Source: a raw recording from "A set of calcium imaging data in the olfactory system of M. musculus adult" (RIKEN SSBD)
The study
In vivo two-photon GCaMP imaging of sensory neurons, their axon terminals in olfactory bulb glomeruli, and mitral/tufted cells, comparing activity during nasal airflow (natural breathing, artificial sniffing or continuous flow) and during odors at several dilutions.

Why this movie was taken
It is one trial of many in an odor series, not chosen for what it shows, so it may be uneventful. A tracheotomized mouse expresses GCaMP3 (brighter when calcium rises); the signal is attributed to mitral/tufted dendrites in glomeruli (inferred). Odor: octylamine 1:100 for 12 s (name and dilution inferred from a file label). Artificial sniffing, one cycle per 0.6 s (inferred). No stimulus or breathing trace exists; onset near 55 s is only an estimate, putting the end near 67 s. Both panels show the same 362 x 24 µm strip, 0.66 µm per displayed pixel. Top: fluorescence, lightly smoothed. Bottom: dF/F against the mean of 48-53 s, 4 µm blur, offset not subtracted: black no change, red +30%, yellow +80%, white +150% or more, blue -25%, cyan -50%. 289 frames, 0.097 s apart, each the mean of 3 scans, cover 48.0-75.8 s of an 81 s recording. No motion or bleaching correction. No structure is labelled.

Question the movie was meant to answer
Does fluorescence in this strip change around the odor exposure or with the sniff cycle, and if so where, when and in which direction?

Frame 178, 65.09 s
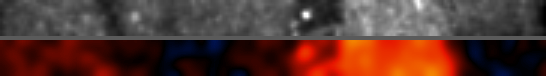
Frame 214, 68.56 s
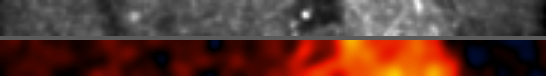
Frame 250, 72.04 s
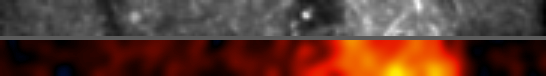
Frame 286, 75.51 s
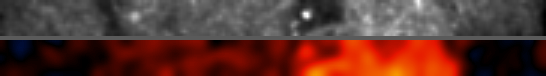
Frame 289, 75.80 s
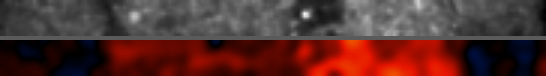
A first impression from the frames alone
Sniff-locked activity outlasts the estimated odor by about 9 s while the first odor responder stays silent. Seen: peaks of about 48-62% continue after 67 s with swings somewhat larger than during odor, and even the last trough (26%) is above every pre-odor peak. The first responder stays near baseline. Its own decay halved in about 0.4 s, so indicator decay cannot explain the persistence. Inference: octylamine retained in the mucosa could drive it, but the fastest responder would then have to stay adapted or blocked. Alternatively, sensory axons or tufts have become more responsive to plain airflow, a short-term memory of odor in the airflow response.

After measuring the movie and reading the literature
One glomerulus stays active after odor ends
In four of four trials from what is probably one mouse, an olfactory bulb glomerulus that already followed the sniff rhythm in plain air stayed bright and rhythmic for nearly nine seconds after a strong odor apparently stopped, while the first glomerulus to respond stayed near baseline; why it persists is untested.

Cause cannot be tested here: there is no odor or airflow trace, no airflow stop, and the excerpt ends at 75.8 s. What can be tested is the observation, and it holds in 4 of 4 trials of one field, probably one mouse.

Seen: the glomerulus right of the central gap (G3) stays raised to the end of each clip. Its lowest value after 67 s (41-46%) exceeds its pre-odor maximum (14-19%) in 4 of 4 trials. It keeps the 0.6 s rhythm, and its swing is larger after odor than before in 4 of 4. The claim that swings also exceed those during odor is weaker: the direction holds in 4 of 4, but in three trials the difference is near the noise, and the highest peaks are lower than during odor in 2 of 4. The first responder stays near baseline, within about -9 to +11%. Three-scan averaging, drift, clipping and duplicate frames do not explain this.

Odor end is inferred but has an internal marker. The middle glomerulus steps up 11.8-12.2 s after each trial's own onset, the largest step in its record, in 4 of 4, and changes sniff phase in 4 of 4. Its return to the pre-odor phase is less certain, as that signal is weak. G3 shows no sustained fall there; it rises in 3 of 4.

Inferred: lingering octylamine is the simplest cause. G3 declines slowly, 3.0-3.5% of F0 per second after 70 s in 4 of 4, and the left glomerulus stays away from its pre-odor phase in 4 of 4, although scattered G3 light could do that. Against it, the middle glomerulus changes abruptly and G3 tends to rise at the marker. A bulb-circuit aftereffect is a serious rival: G3 is suppressed early in 4 of 4 and the middle glomerulus stays up to the end in 4 of 4.

The airflow-memory idea is not excluded but is not needed. Relative to local brightness, the swing is clearly above pre-odor in only 1 of 4. Timing is not shown to be unchanged: a phase shift at odor end is seen in trial 20 and marginally in 18. The quiet first responder is weak evidence, having no clear plain-air rhythm in 3 of 4.

The nearest opened paper, PMC13066794, reports glomerular activity outlasting odor by 10-15 s or more, but as an inverted pattern. New here is a sniff-resolved continuing response in one airflow-driven glomerulus. The source paper could not be opened and may plot it.

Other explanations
1. Bulb-circuit aftereffect (release from inhibition or prolonged tuft depolarization), about 30%. FOR: G3 is suppressed early, mean -13, -14, -17, -7% (4 of 4), and rises as the first responder falls; the middle glomerulus stays about +19-20% to the end (4 of 4); G3 rises at the marker in 3 of 4; published post-odor glomerular activity lasts 10-15 s. AGAINST: G3 is a continuing ON response, not an OFF response. Inhibition was not manipulated.
2. Greater responsiveness to plain airflow in axons or tufts (the reader's memory), about 12%. FOR: G3 was the strongest airflow follower before odor; its swing is larger after than before in 4 of 4. AGAINST: most of the rise is tonic; relative to local brightness the swing is clearly raised in only 1 of 4; enlargement is already present during odor.
3. Carrier flow or valve change at odor end, about 5%: small rises in middle, left and often G3 at one time would fit; no flow record. It would not by itself explain G3's level, already high.
4. Delivery continues to the end, about 2%. Against: marker at 11.8-12.2 s after onset, matching 12 s, in 4 of 4.
5. Drift, focus, bleaching, averaging or display, about 1%. Three-scan averaging gives about 6 frames per sniff, so the 0.6 s rhythm is resolved; 4 um blur and ROI averaging can mix neighboring light but not create G3's large local rise. Excerpting hides the return to baseline. Compression and missing offset affect amplitudes.
6. Slow indicator decay alone: excluded by continuing swings and the 0.39 s fall in 3 of 4.
The quiet first responder says little about rival 2: it had no clear plain-air rhythm before odor in 3 of 4.

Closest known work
Nearest opened: PMC13066794, mitral/tufted glomeruli in Thy1-GCaMP6f mice. Same: odor-specific glomerular activity outlasts odor, decodable 10-15 s after 1 s odors and through the 50-55 s intervals with repeats. Differs: post-odor pattern is anticorrelated with the ON pattern, whereas G3 continues its ON response; the passages read do not resolve sniffs or test airflow gain. What is left as new: a sniff-resolved, continuing response in one airflow-driven glomerulus, beside one that changes sniff phase at the inferred odor end (one field, 4 trials).
PMC3578271 (opened): transient OFF responses in juxtaglomerular cells with latency following odor duration, like the middle glomerulus's step; not sniff-resolved.
PMC13116878 (opened): airflow drives glomerulus-specific basal activity; no post-odor enhancement in passages read.
PMC4585128 (opened, keyword search gave no match; abstract): habituation after 30 s odor attributed to reduced peripheral input.
PMC3761593 (Patterson et al. 2013, from memory; tried, not in the open collection).
PMC7378796 (abstract only): respiration-locking of OSNs and projection neurons.

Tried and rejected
G3 step test at odor end: +5.3, +13.4, -6.9, +15.7; this replaces an earlier statement that G3 ignores the marker. G3 phase jump at odor end with a constant clock: -1+-13, -51+-18, 7+-9, -22+-12 deg: none detected in 2 of 4, a shift in trial 20 and a marginal one in trial 18, so 'unchanged timing' is not claimed. Absolute phase across 20 s: a 0.01 Hz frequency error mimics tens of degrees. Registration, clipping and duplicates: no artefact. Pixel maps: gradual change only, no new source at odor end. Searches for a lingering amine response returned none.

